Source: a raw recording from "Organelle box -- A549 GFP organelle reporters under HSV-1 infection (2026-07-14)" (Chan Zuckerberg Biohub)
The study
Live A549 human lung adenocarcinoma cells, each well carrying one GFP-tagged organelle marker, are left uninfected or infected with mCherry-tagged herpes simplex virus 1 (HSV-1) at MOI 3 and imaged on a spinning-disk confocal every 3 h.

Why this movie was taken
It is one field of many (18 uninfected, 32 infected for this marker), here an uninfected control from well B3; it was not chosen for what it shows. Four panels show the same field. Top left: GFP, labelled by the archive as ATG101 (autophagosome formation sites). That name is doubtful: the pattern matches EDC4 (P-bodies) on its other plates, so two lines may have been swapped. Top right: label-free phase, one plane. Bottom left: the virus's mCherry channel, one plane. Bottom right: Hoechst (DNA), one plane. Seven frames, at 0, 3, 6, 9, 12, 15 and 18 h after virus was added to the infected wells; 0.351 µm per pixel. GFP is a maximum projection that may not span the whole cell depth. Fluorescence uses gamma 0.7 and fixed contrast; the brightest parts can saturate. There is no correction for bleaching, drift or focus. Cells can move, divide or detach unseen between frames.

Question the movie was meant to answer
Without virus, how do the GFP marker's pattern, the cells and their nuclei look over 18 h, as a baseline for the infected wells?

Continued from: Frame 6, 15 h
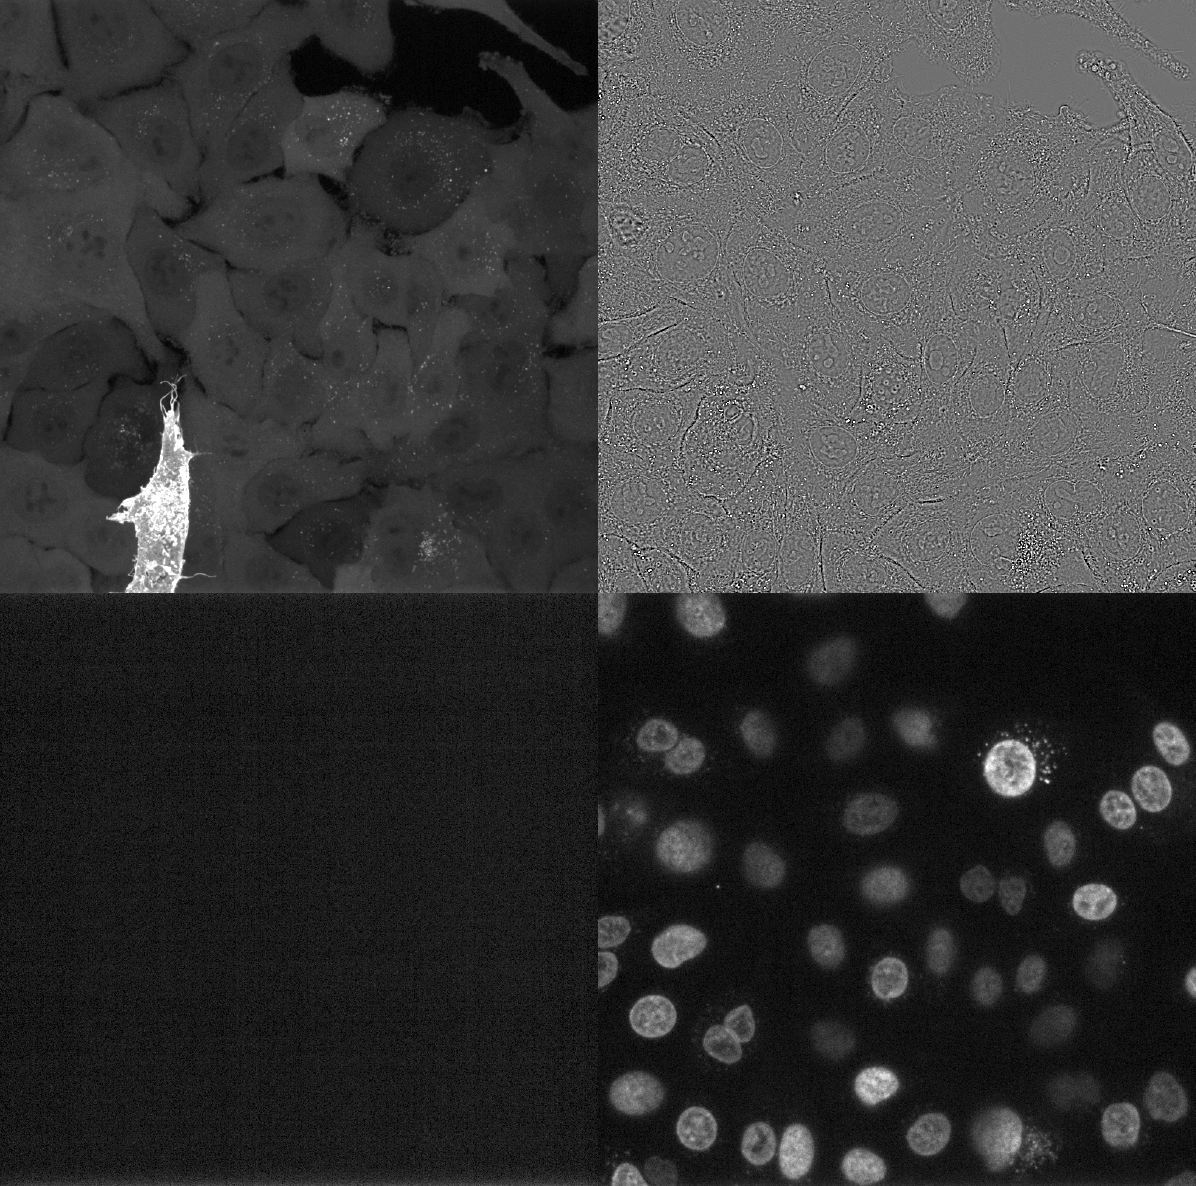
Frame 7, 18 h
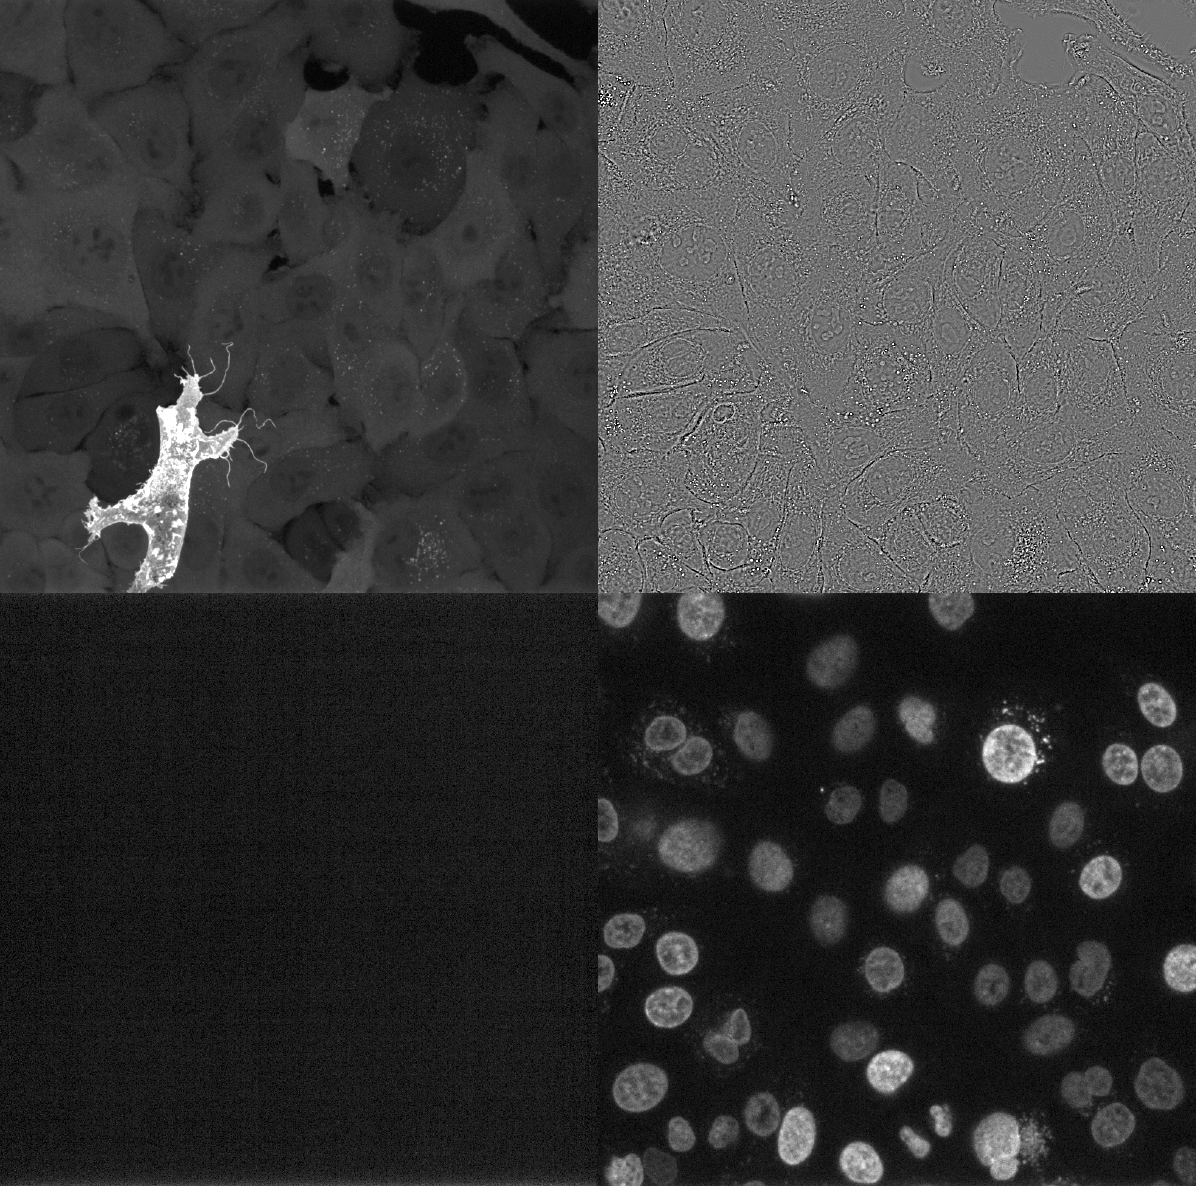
The uninfected sheet divides most actively here: three nuclei have each given way to two. Two pairs are smooth and respread, one in the interior just behind the free edge and one in cells against the GFP-bright cell. The third is in a GFP-dim cell near the lower margin, where small, compact, irregular nuclei lie in two adjoining bodies split by a clear boundary. Cleavage is therefore far advanced or complete, in telophase or very early G1, before chromatin fully decondenses.

Neighbours have spread into the large gap, leaving about 3% of the field uncovered. The GFP-bright cell has grown several arms tipped with fine filaments, and the dim edge cell has respread again. The brighter edge cell has lost most of its brightest foci but keeps many small ones, and foci are fainter in many others as nuclei sharpen again, so focus could explain much of this. A round vacuole-like space is again clear in the dim binucleate cell, whose paired nuclei have become smaller.

Sharper nuclei show bilobed shapes and faint Hoechst specks around many, so specks are not confined to the dim cells; dye accumulating in lysosomes is likely. mCherry stays empty: mitosis, lobed nuclei and cell-to-cell differences in foci all belong to the virus-free baseline.

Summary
A549 cells without virus migrate, divide and close gaps, while a GFP protein divides between cytosol and small foci. If it is EDC4, these are P-bodies; if ATG101, autophagosome initiation sites. Foci were sharp at 0 h, except in a metaphase cell whose GFP was nearly smooth. By 3 h that cell had divided and one daughter had foci again. Across the sheet foci fell by about two thirds per cell area and cytosol dimmed by about 14% by 3 h. Other uninfected fields and an infected one also lost foci then, so settling after handling or another shared effect is likely. Cytosolic GFP then held roughly steady, which argues against progressive bleaching. Later swings in foci (clearer at 9 and 15 h, sparser at 12 and 18 h) followed the sharpness of the nuclei and did not recur together in other fields, so focus probably caused much of them. Further divisions were complete by 9 h and 15 h, and three more appeared at 18 h, one with still-compact daughter chromatin. Gaps shrank from about 37% to 3% of the field. Two binucleate cells persisted. One ragged chromatin mass dimmed faster than its neighbour and was gone by 15 h, probably a dying cell degraded or detached; a second granular body with Hoechst specks, seen clearly at 9 h, was fading at 18 h.

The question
Partly answered. For cells and nuclei the baseline is clear: from 0 to 18 h, most nuclei stay smooth and textured, at least six divisions occur, gaps fill and mCherry stays empty. Binucleate, bilobed and occasional dying cells arise without virus. Nuclear Hoechst fades by over 40%, so dimmer DNA alone is not a viral effect. For GFP, the partition into even cytosol and fine foci persists, with one large fall in foci between 0 and 3 h. That fall also occurs in other uninfected fields, so an infected-well decline then needs matched controls. Changing focus and uncertain projection depth prevent firm later counts. The movie cannot say whether the marker is EDC4 or ATG101, and this field alone cannot give the range across wells.

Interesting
1. Two binucleate cells kept paired nuclei for 18 h without dividing. In the lower one vacuole-like spaces were present from 6 h, the nuclei became wedge-shaped at 12 h, and their combined area fell from about 300 to 210 µm² between 6 and 18 h. Failed cytokinesis can activate p53 in A549 (PMC5287111), though it need not arrest cells (PMC554097). Most mononucleate neighbours did not visibly divide either, so arrest is only a guess. Test with FUCCI, p21 staining and longer imaging.

2. In two cells with coarse puncta, GFP and Hoechst specks share a perinuclear region, and in the lower cell they gather into one cluster by 15 h. Only some coincide, so part of the GFP signal could be lysosomes holding dye or autofluorescent material, and the rest P-bodies. Test with LAMP1 or LysoTracker, and unlabelled, Hoechst-free cells.

3. The GFP-bright cell crawled in, its nucleus visible from 9 h, and grew filament-tipped arms by 18 h. Even below saturation its GFP marks the surface and internal patches and spares the nucleus, unlike its neighbours, and no such cell occurs in the four other fields checked. It may be an overexpresser or a contaminant from another tagged line, which matters given the suspected swap. Low to moderate confidence. Test with lower exposure, then sort and genotype the tagged locus.

